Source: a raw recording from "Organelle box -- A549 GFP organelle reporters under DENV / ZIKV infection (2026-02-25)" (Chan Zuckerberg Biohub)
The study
Live A549 human lung adenocarcinoma cells, each well carrying one GFP-tagged organelle marker, are imaged every 6 h with dengue virus, with Zika virus, or uninfected (two wells). This marker has 9 dengue fields (C3), 8 Zika fields (D3) and 17 control fields (A3, B3).

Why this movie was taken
It is one field of many in a survey of organelles during infection, not chosen for what it shows, and may be uneventful. It comes from dengue well C3. Left: GFP-tagged NCLN, an endoplasmic reticulum marker, as a maximum projection that may not span the whole cell depth; gamma 0.7, fixed contrast, and the brightest parts can saturate. Right: label-free phase of the same field, one plane. 0.352 µm per pixel; spinning-disk confocal. Four frames, at 0, 6, 12 and 18 h after the first; filming began a few hours after virus was added, dose not given. No channel reports which cells are infected. Cells can move, divide or detach unseen between frames. No correction for bleaching, drift or focus was added. Fields of one well may overlap and are not independent replicates.

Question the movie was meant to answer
Do the ER marker's distribution and brightness, and the cells' shape and number, change over 18 h in a dengue-virus well, and if so, how?

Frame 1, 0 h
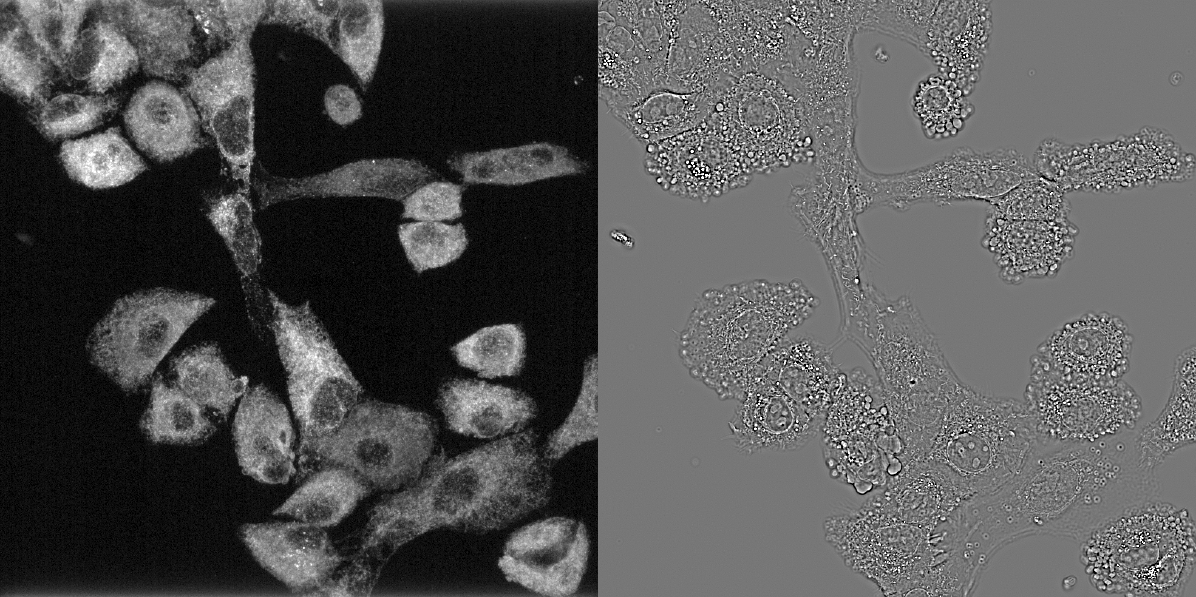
These A549 lung carcinoma cells carry GFP on NCLN (nicalin), an ER membrane protein. In other work, nicalin partners with NOMO and TMEM147 at the translocon that helps ribosomes insert multi-spanning membrane proteins. Dengue depends on this same membrane: its polyprotein is threaded through the ER, its genome is copied in ER invaginations, and new particles bud into the lumen. The experiment asks whether that demand rearranges the ER, alters NCLN level or harms the cells.

A few hours after virus addition, the ER still fills the cytoplasm as a continuous, finely granular network. It thins toward the cell edges and outlines the nuclear envelope, most sharply in the stretched cells bridging the upper and lower groups. Nuclei look less empty in the compact cells, probably because the projection includes ER above or below them. Brightness differs between neighbours, which may reflect expression or cell thickness.

The cells already fall into two states: flat, elongated ones with smooth edges, and compact ones fringed with round, bleb-like protrusions in phase. Blebbing suggests cortical stress or weak spreading, but infection, handling or incomplete attachment could each cause it. Two cells abutting along a straight border may be recent daughters. No infection-specific ER change can be identified yet.

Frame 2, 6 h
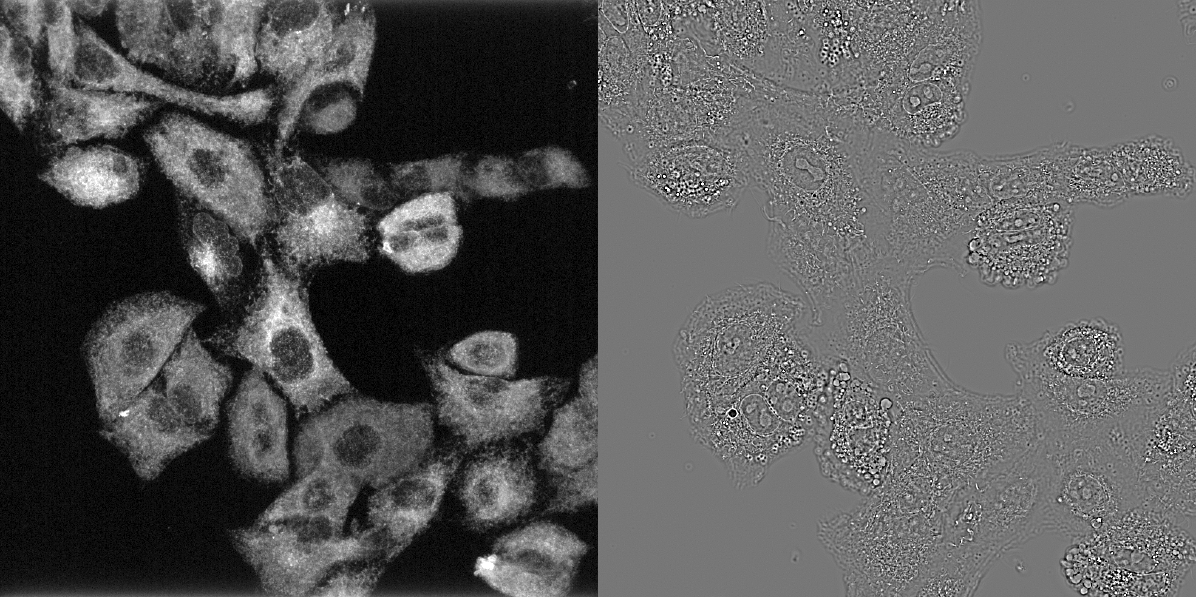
The cells have mostly spread and rearranged rather than deteriorated, and the area they cover grows by about a quarter. Several compact, blebbing cells in the upper-left and right-hand groups have given way to flatter cells with broad, thin margins, and the sparse bridge between groups is now filled by overlapping cells. Regained adhesion and lower cortical tension would explain this, and uninfected cells also gain area over these hours. The recovery is not general: one right-hand cell, the abutting pair and the elongated cell in the lower centre are still blebbed. That elongated cell now shows two nuclei in line, so it is binucleate or has just divided. Migration makes some identities uncertain over 6 h.

The ER stays continuous and granular, with nuclei clearer where cells have flattened. Two bridge cells concentrate NCLN beside the nucleus; in the one with a lobed nucleus the peak is about five times the cell's median. Dengue can gather ER membranes there, but a bridge cell was already nearly as asymmetric at 0 h, so cell shape and thickness may explain it equally well. The horizontal chain is dimmer, perhaps from thinning, focus or bleaching. The abutting pair has become a compact body with elongated, parallel nuclei; whether it is still two cells is unclear.

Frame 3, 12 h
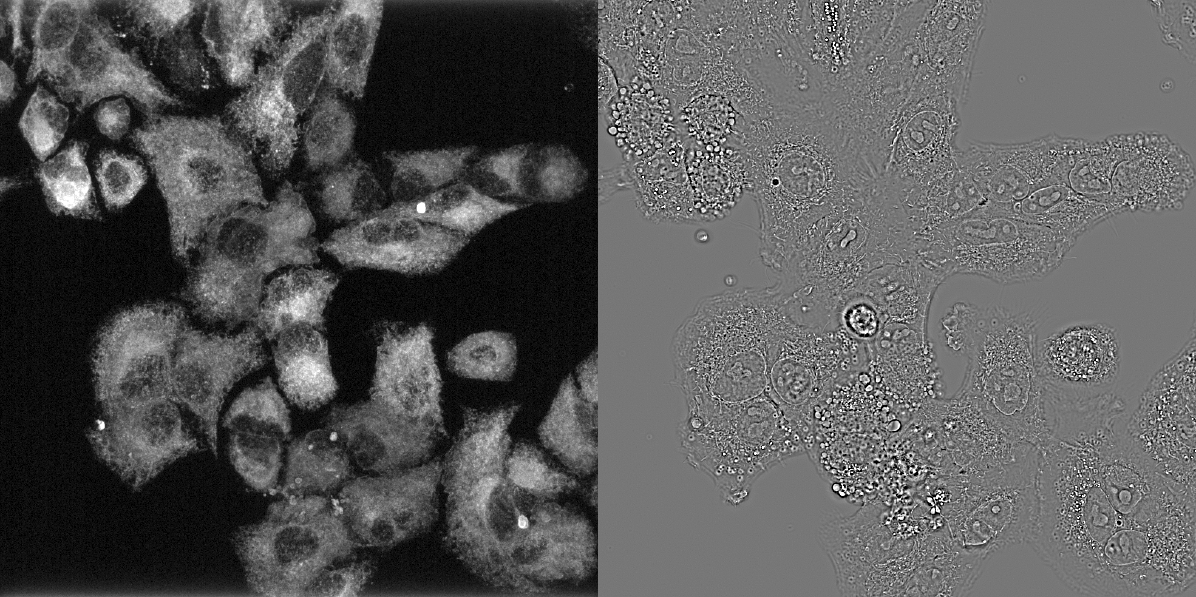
Blebbing looks like a state cells can enter and leave. The compact pair with parallel nuclei has flattened into two smooth, elongated cells beside the horizontal chain, and blebs have receded in the compact body at lower right, although an isolated cell above it stays compact and blebbed. Meanwhile several small, NCLN-bright cells in the left group now bleb heavily, after contraction, division or arrival from outside, and the elongated cell in the lower centre is still in a blebbed patch.

That cell, which had two nuclei at 6 h, is now two mirror-image halves with a thin NCLN line between the facing nuclei and ER displaced outward. The line favours two daughters over one binucleate cell, and the nuclear division came before 6 h. The large bridge cell has given way to two smaller cells, either daughters or arrivals; both hold dense NCLN on one side of the nucleus. Where the two 6 h accumulators lay, flat cells now carry mostly diffuse ER, so those accumulations either dispersed or moved away with their cells. Compact shape could pile up ER this way without viral remodelling.

A rounded, refractile body with almost no NCLN signal now sits over the bridge, and vesicular debris lies beside the lower-centre pair, the first likely signs of cell death. A few intensely NCLN-positive specks may be fragments or protein aggregates. Widespread cell loss is not evident.

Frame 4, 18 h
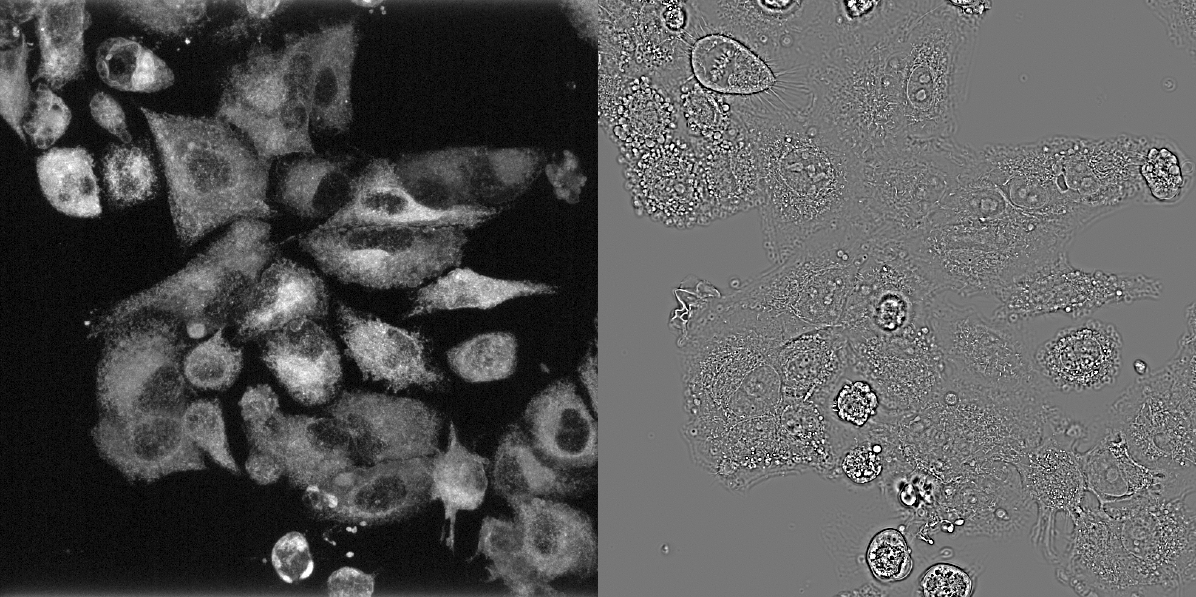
Cell rounding and probable death are the main events of this interval. About ten strongly refractile rounded or fragmented bodies are present, against one at 12 h, and the area covered by cells falls slightly after growing until now. The mirror-image pair has been replaced, in the same two places, by two rounded bodies about 15 µm across, so both daughters have probably contracted and are dying. A lobed body less than half the size of the chain's former end cell sits where that cell ended, joined to the chain by thin strands; it is probably that cell's remnant. A rounded cell near the lower edge has NCLN condensed into bright crescents, as in a collapsing ER. A lower-right cell has retracted to a compact body trailing fibres. Most other cells stay spread, so this is local loss, not collapse of the culture.

Division continues alongside. The smooth ovoid cell with retraction fibres at upper left has a plate-like row across a zone cleared of NCLN and ringed by ER, which fits metaphase; ER is excluded from the metaphase spindle zone (PMC13337110).

NCLN now forms a dense, sharply bounded patch of about 100 µm² against the nucleus of a flat chain cell, where signal was more modestly raised at 12 h, and a band beside its neighbour's nucleus. The bridge cells keep theirs. Compact shape therefore does not explain every accumulation. Dengue-driven ER gathering fits, but so does local ER stacking or overlap. Many cells retain diffuse ER.

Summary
NCLN marks the ER membrane where multi-spanning proteins are inserted, and where dengue makes its polyprotein and copies its genome. At 0 h the ER was a granular network through the cytoplasm and around nuclei, and cells were either flat or compact and blebbed. By 6 h many compact cells had spread and the bridge had filled in, while two bridge cells held NCLN beside the nucleus and a blebbed lower-centre cell showed two nuclei. By 12 h the compact pair next to the chain had flattened, but heavy blebbing reappeared at upper left, so cells probably enter and leave this state as cortical tension and adhesion change. The two-nucleus cell had become two facing halves, and the first refractile rounded body appeared. By 18 h there were about ten rounded or fragmented bodies, two of them where those halves had been, and a lobed probable remnant at the chain's end. One cell was probably in metaphase. Dense juxtanuclear NCLN lay in the bridge cells and two flat chain cells. Most cells stayed spread with diffuse ER, so the culture remained largely intact.

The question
This movie answers partly. NCLN distribution changes in a minority. Juxtanuclear accumulation is already strong in a bridge cell at 0 h and strongest, relative to the rest of its cell, in one at 6 h; what is new at 18 h is a dense patch in a flat chain cell. Most cells keep a diffuse network. Median NCLN signal within cells falls by about 17% over 18 h, but four uninfected fields fall by 3 to 17%, so spreading, focus or bleaching could explain it. Locally dense NCLN rises from about 1 to 3% of cell area here and roughly doubles in a second dengue field, while staying below 2% in the control fields. Shape shifts both ways, with spreading at 6 h, renewed local blebbing at 12 h and rounding at 18 h. Cell-covered area grows until 12 h and then slips by about 8%, as rounded bodies accumulate; the second dengue field levels off, while all four control fields keep growing and have few rounded bodies at 18 h. Cell number cannot be counted reliably. These differences fit a dengue effect on survival and ER packing, but rest on two fields of one well with no infection reporter, so dengue is not shown to be the cause.

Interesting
Neighbouring cells share the ER phenotype: by 18 h, dense NCLN occurs in two adjacent bridge cells and two adjacent chain cells, the latter probably descended from the abutting pair. Inherited ER organisation, infection of a common parent or local viral spread could explain this. Confidence is low to moderate; lineage tracking every 10 minutes, followed by NS3 and dsRNA staining, would test it.

Blebbing is regional and reversible in some cells. It receded in several right-hand cells by 12 h, though one isolated cell there stayed blebbed throughout, and it intensified in an upper-left cluster where it persisted at 18 h. The long-blebbed lower-centre pair apparently ended as two rounded bodies, so blebbing may precede either recovery or death. Blebs also occur in uninfected wells. Confidence is moderate for reversibility, low for coordination between neighbours; ROCK inhibition with rapid imaging in infected and control wells would help.

The 18 h chain patch is sharply bounded, unlike the diffuse gradient expected from thickness alone, and covers about 100 µm². In other work Zika gathers ER into perinuclear replication compartments of 50 to 300 µm², rising from 16 h after infection, and dengue forms similar ones (PMC10754076). The patch could be such a compartment, stacked ER or overexpressed NCLN clustering. Equally strong accumulations at 0 and 6 h warn against reading every one as viral. Confidence in the patch is good, its cause unknown; z-stacks, a second ER marker and correlative electron microscopy could distinguish these.

